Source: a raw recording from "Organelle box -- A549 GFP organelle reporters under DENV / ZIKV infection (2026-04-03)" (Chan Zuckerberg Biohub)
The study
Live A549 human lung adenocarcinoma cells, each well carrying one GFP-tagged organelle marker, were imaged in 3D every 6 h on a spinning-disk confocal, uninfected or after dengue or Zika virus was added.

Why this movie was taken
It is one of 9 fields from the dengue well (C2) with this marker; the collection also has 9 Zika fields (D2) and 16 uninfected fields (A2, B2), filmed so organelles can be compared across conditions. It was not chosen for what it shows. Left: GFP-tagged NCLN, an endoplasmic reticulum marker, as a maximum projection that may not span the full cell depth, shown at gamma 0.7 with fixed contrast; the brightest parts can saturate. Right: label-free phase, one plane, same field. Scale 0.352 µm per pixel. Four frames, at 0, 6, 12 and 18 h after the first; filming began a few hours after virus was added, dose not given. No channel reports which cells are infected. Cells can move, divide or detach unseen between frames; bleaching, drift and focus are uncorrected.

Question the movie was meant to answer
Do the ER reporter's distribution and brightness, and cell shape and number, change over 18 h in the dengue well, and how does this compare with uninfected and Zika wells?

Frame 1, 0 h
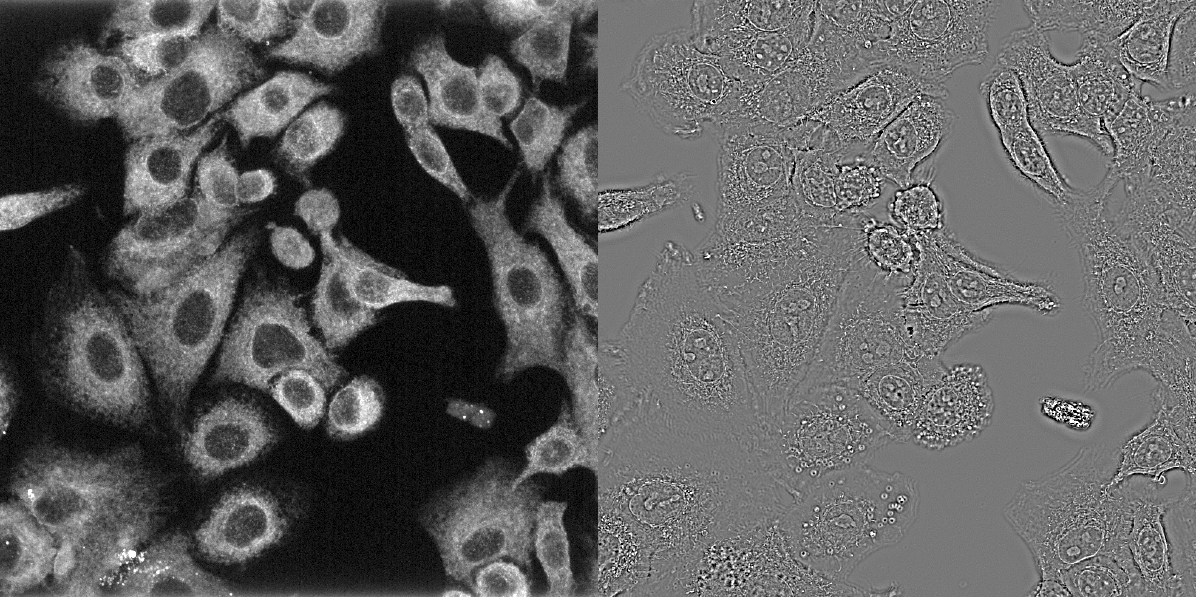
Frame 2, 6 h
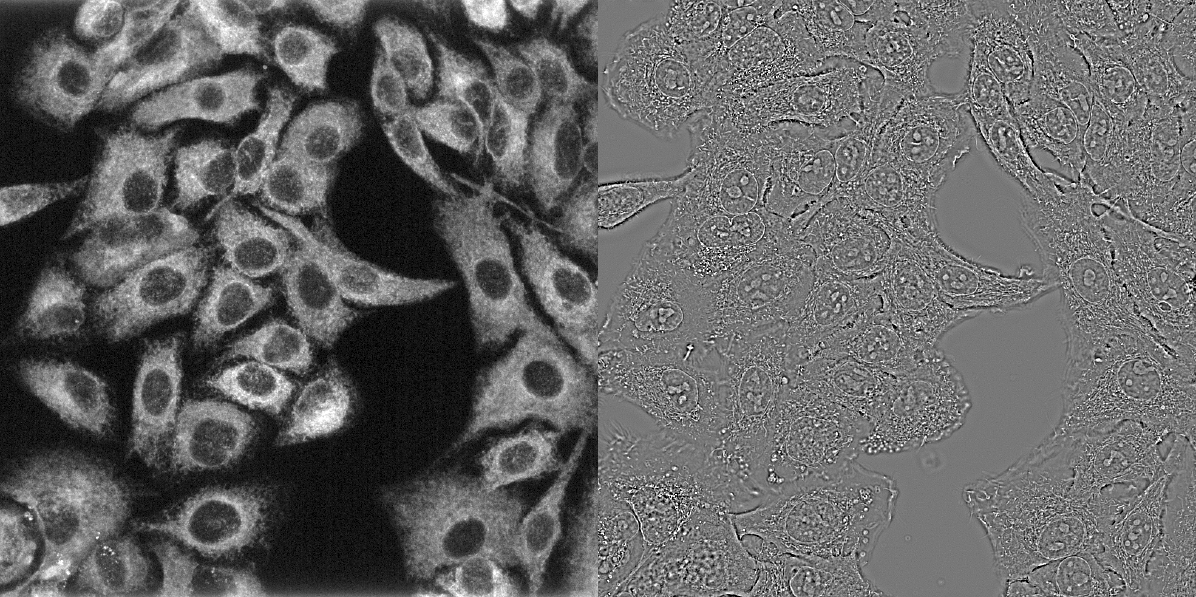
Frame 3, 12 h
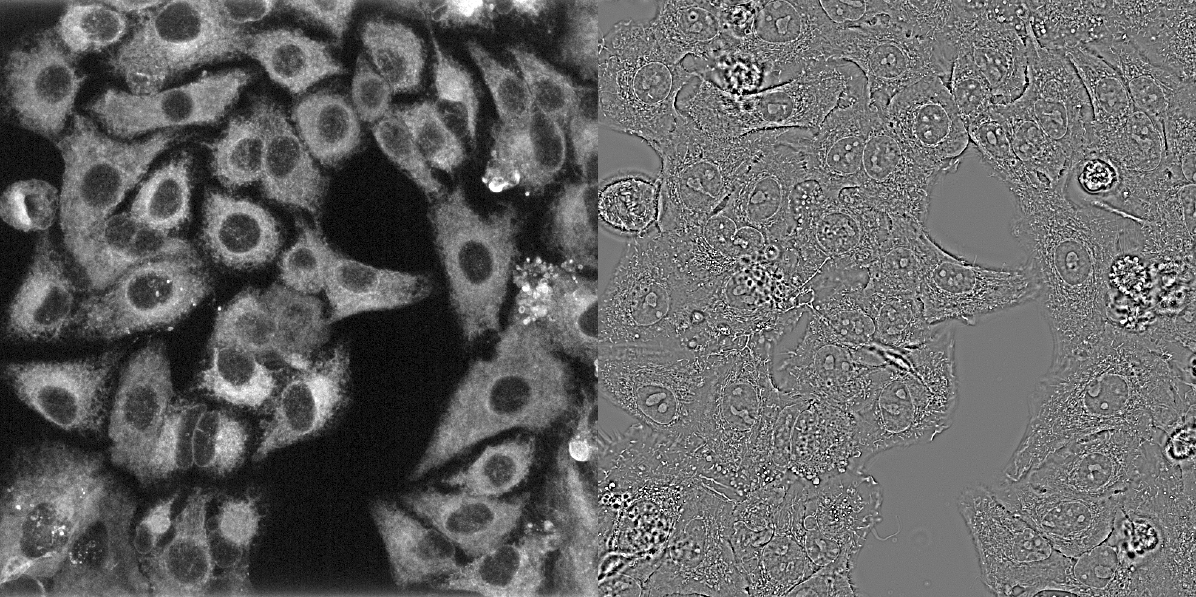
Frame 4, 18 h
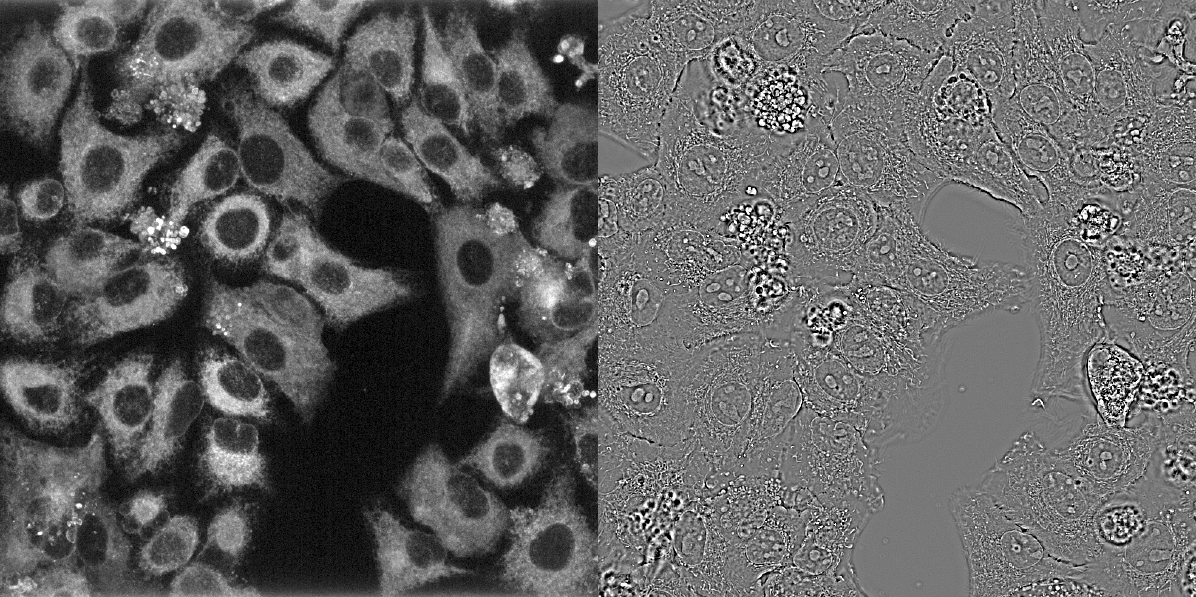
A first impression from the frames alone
Dense one-sided ER masses persist beside nuclei, one of them indented or cleft. Seen: several attached cells hold NCLN packed against one flank of the nucleus at 12 h. Similar cells remain there at 18 h, one with a dense mass directly beneath a cleft nucleus. Elsewhere in the layer most cells keep NCLN spread around the nucleus. Known: flaviviruses gather ER into perinuclear replication compartments, and a juxtanuclear mass can indent a nucleus. Inference: neighbouring cells sharing this form could be an infected focus. They could also be sister cells or crowded gap-edge cells. The two facing nuclei could alternatively be one binucleate cell that shares an ER mass, for example after failed cytokinesis. Uninfected fields also show some off-centre ER, so this is not specific.

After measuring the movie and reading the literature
One-sided ER and cleft nuclei in uninfected cells
In the dengue well 4 neighbouring cells at 12 h pack their endoplasmic reticulum on one side of the nucleus and 1 nucleus at 18 h is cleft, but off-centre reticulum also appears in 3 of 3 uninfected fields opened, with one cleft, equally dense example, so the pattern cannot by itself be read as a sign of infection.

The endoplasmic reticulum (ER) is continuous with the nuclear envelope and fills the cell body, so a nucleus sitting to one side leaves most ER on the other. Flaviviruses can also gather ER beside the nucleus. Which is seen at the lower gap margin of this dengue field? The two decisive tests, viral antigen and the z-stack, cannot be run here, and scoring was not blind.

The observation is real. At 12 h, 4 neighbouring nuclei carry NCLN on one flank; at 18 h, 3 do, one of them cleft. The masses measured are 1.9 to 3.3 times the field's cell median and not saturated. Two details change its meaning. The facing nuclei each have their own outer mass, which suggests sister cells more than one cell with a shared mass; no division was seen. And the cleft opens away from the mass, so the mass is not seen indenting it. A one-sided cell is also at this edge at 0 and 6 h.

The controls weaken the infection reading. All 3 uninfected fields contain off-centre ER and lobed or indented nuclei by eye. In one, uninfected2_6, a deeply cleft nucleus on a dense mass appears at 6, 12 and 18 h, probably one cell, at 2.3 to 3.0 times the cell median against 2.9 for the dengue cleft cell. Examples in the other uninfected well are weaker. Automatic asymmetry exceeds 0.25 in 13 of 107 dengue, 14 of 107 uninfected and 5 of 53 Zika cell-frames at 12-18 h.

Against this reading: a looser cut leans towards dengue (31 against 21 of 107), cell A is denser than any control box, and the detector misses the facing pair and the cleft nucleus. A small enrichment remains possible. Fields of one well are not independent, and clustering of one-sided neighbours was not tested.

The best explanation is ordinary A549 variation: off-centre and lobed nuclei, with cell bodies whose height a maximum projection can turn into a dense mass. Cause is inferred; only the form and its presence in uninfected fields are seen.

The record has no paper. The nearest known work is PMC13288479: one-sided clustering of Zika and West Nile replication vesicles with ER in A549, with symmetric ER in mock cells. Perinuclear ER compartments are known for Zika and dengue (PMC10754076). Virus-free causes are published too: ER accumulation at wound edges (PMC9120458) and vimentin-driven nuclear lobing (PMC11647624). What is left is a caution: one-sided NCLN and a cleft nucleus cannot by themselves call an A549 cell infected.

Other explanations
1. Flavivirus ER compartment or infected focus (about 15% for at least one of these cells). For: published one-sided clustering in Zika- and West Nile-infected A549 (PMC13288479), perinuclear ER compartments in dengue (PMC10754076), the lean at the 0.20 cut, and PMC13288479 reporting symmetric ER in mock cells. Against: no excess at 0.25 or 0.30, a dense cleft control cell, one-sided ER at the gap edge from 0 h (already a few hours after virus, so weak). Untested: no infection marker.

2. Binucleate cell sharing one mass (about 10% for the pair). For: the nuclei abut with no clear cytoplasm between. Against: two outer masses, and two separated nuclei at 18 h (identity inferred).

3. Cell thickness or an overlapping neighbour in the maximum projection (likely contributes, about 50%, not exclusive of ordinary variation). A projection can make a tall cell body look like a dense mass and can hide ER above or below a nucleus. Untestable here.

4. Gap-edge polarity (PMC9120458). Fits B, whose mass faces the gap; does not fit the facing pair, whose masses point opposite ways.

5. Saturation or display scaling: rejected. Focus is uncorrected; neighbours in the same frame look even, by eye.

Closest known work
Nearest: PMC13288479 (passages read): Zika and West Nile replication vesicles, with calnexin-positive ER (shown for West Nile), cluster on one side of the nucleus in A549. Same: cell line and one-sided ER. Differs: virus stained, mock calnexin reported symmetric, no dengue result or cleft nuclei in the passages read. Left as new here: only the caution that some uninfected NCLN-GFP A549 cells are also one-sided.

PMC10754076 (passages read): live imaging of ER concentrating into perinuclear compartments in Zika, dengue in its supplement. Differs: co-stained for dsRNA/NS proteins, uninfected controls.

PMC9640912 (passages read): perinuclear ER signal rises over time in dengue-infected cells with an infection reporter. Differs: intensity, not one-sidedness.

PMC7708840 (passages read): Zika induces a crescent of dense central ER. Differs: super-resolution, U87 cells.

PMC9120458 (passages read): ER accumulates by the nucleus as it moves rearward in wound-edge cells without virus. Same: gap-edge setting.

PMC11647624 (passages read): perinuclear vimentin drives lobed or crumpled nuclei in cancer cells, including TGF-beta-treated A549, without virus.

PMC12968617 (passages read): vimentin aggregates near the nucleus in dengue-infected U2OS.

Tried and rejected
- Two earlier nucleus segmentations: one outlined gaps and missed many nuclei, one crashed.
- Final threshold-tree detector: finds A, B and bright Zika cells (scores 0.25-0.41), but misses the facing pair and the 18 h cleft cell, so those were measured by hand.
- Hand ellipse rings: the 18 h cleft cell scored only 0.13 and 1.4 and its neighbour 0.18 and 1.8. These go against strong one-sidedness but are contaminated by cell A, so boxes were used.
- Counting compact bright masses by intensity: mixes in rounded and dying cells and does not separate conditions; not used.
- By eye, ZIKV_6 at 12-18 h has tighter, sharper-edged bright ER masses than the other fields. One field and no working metric, so no claim.
- Not run: blind scoring, neighbour-clustering test, field-level statistics.

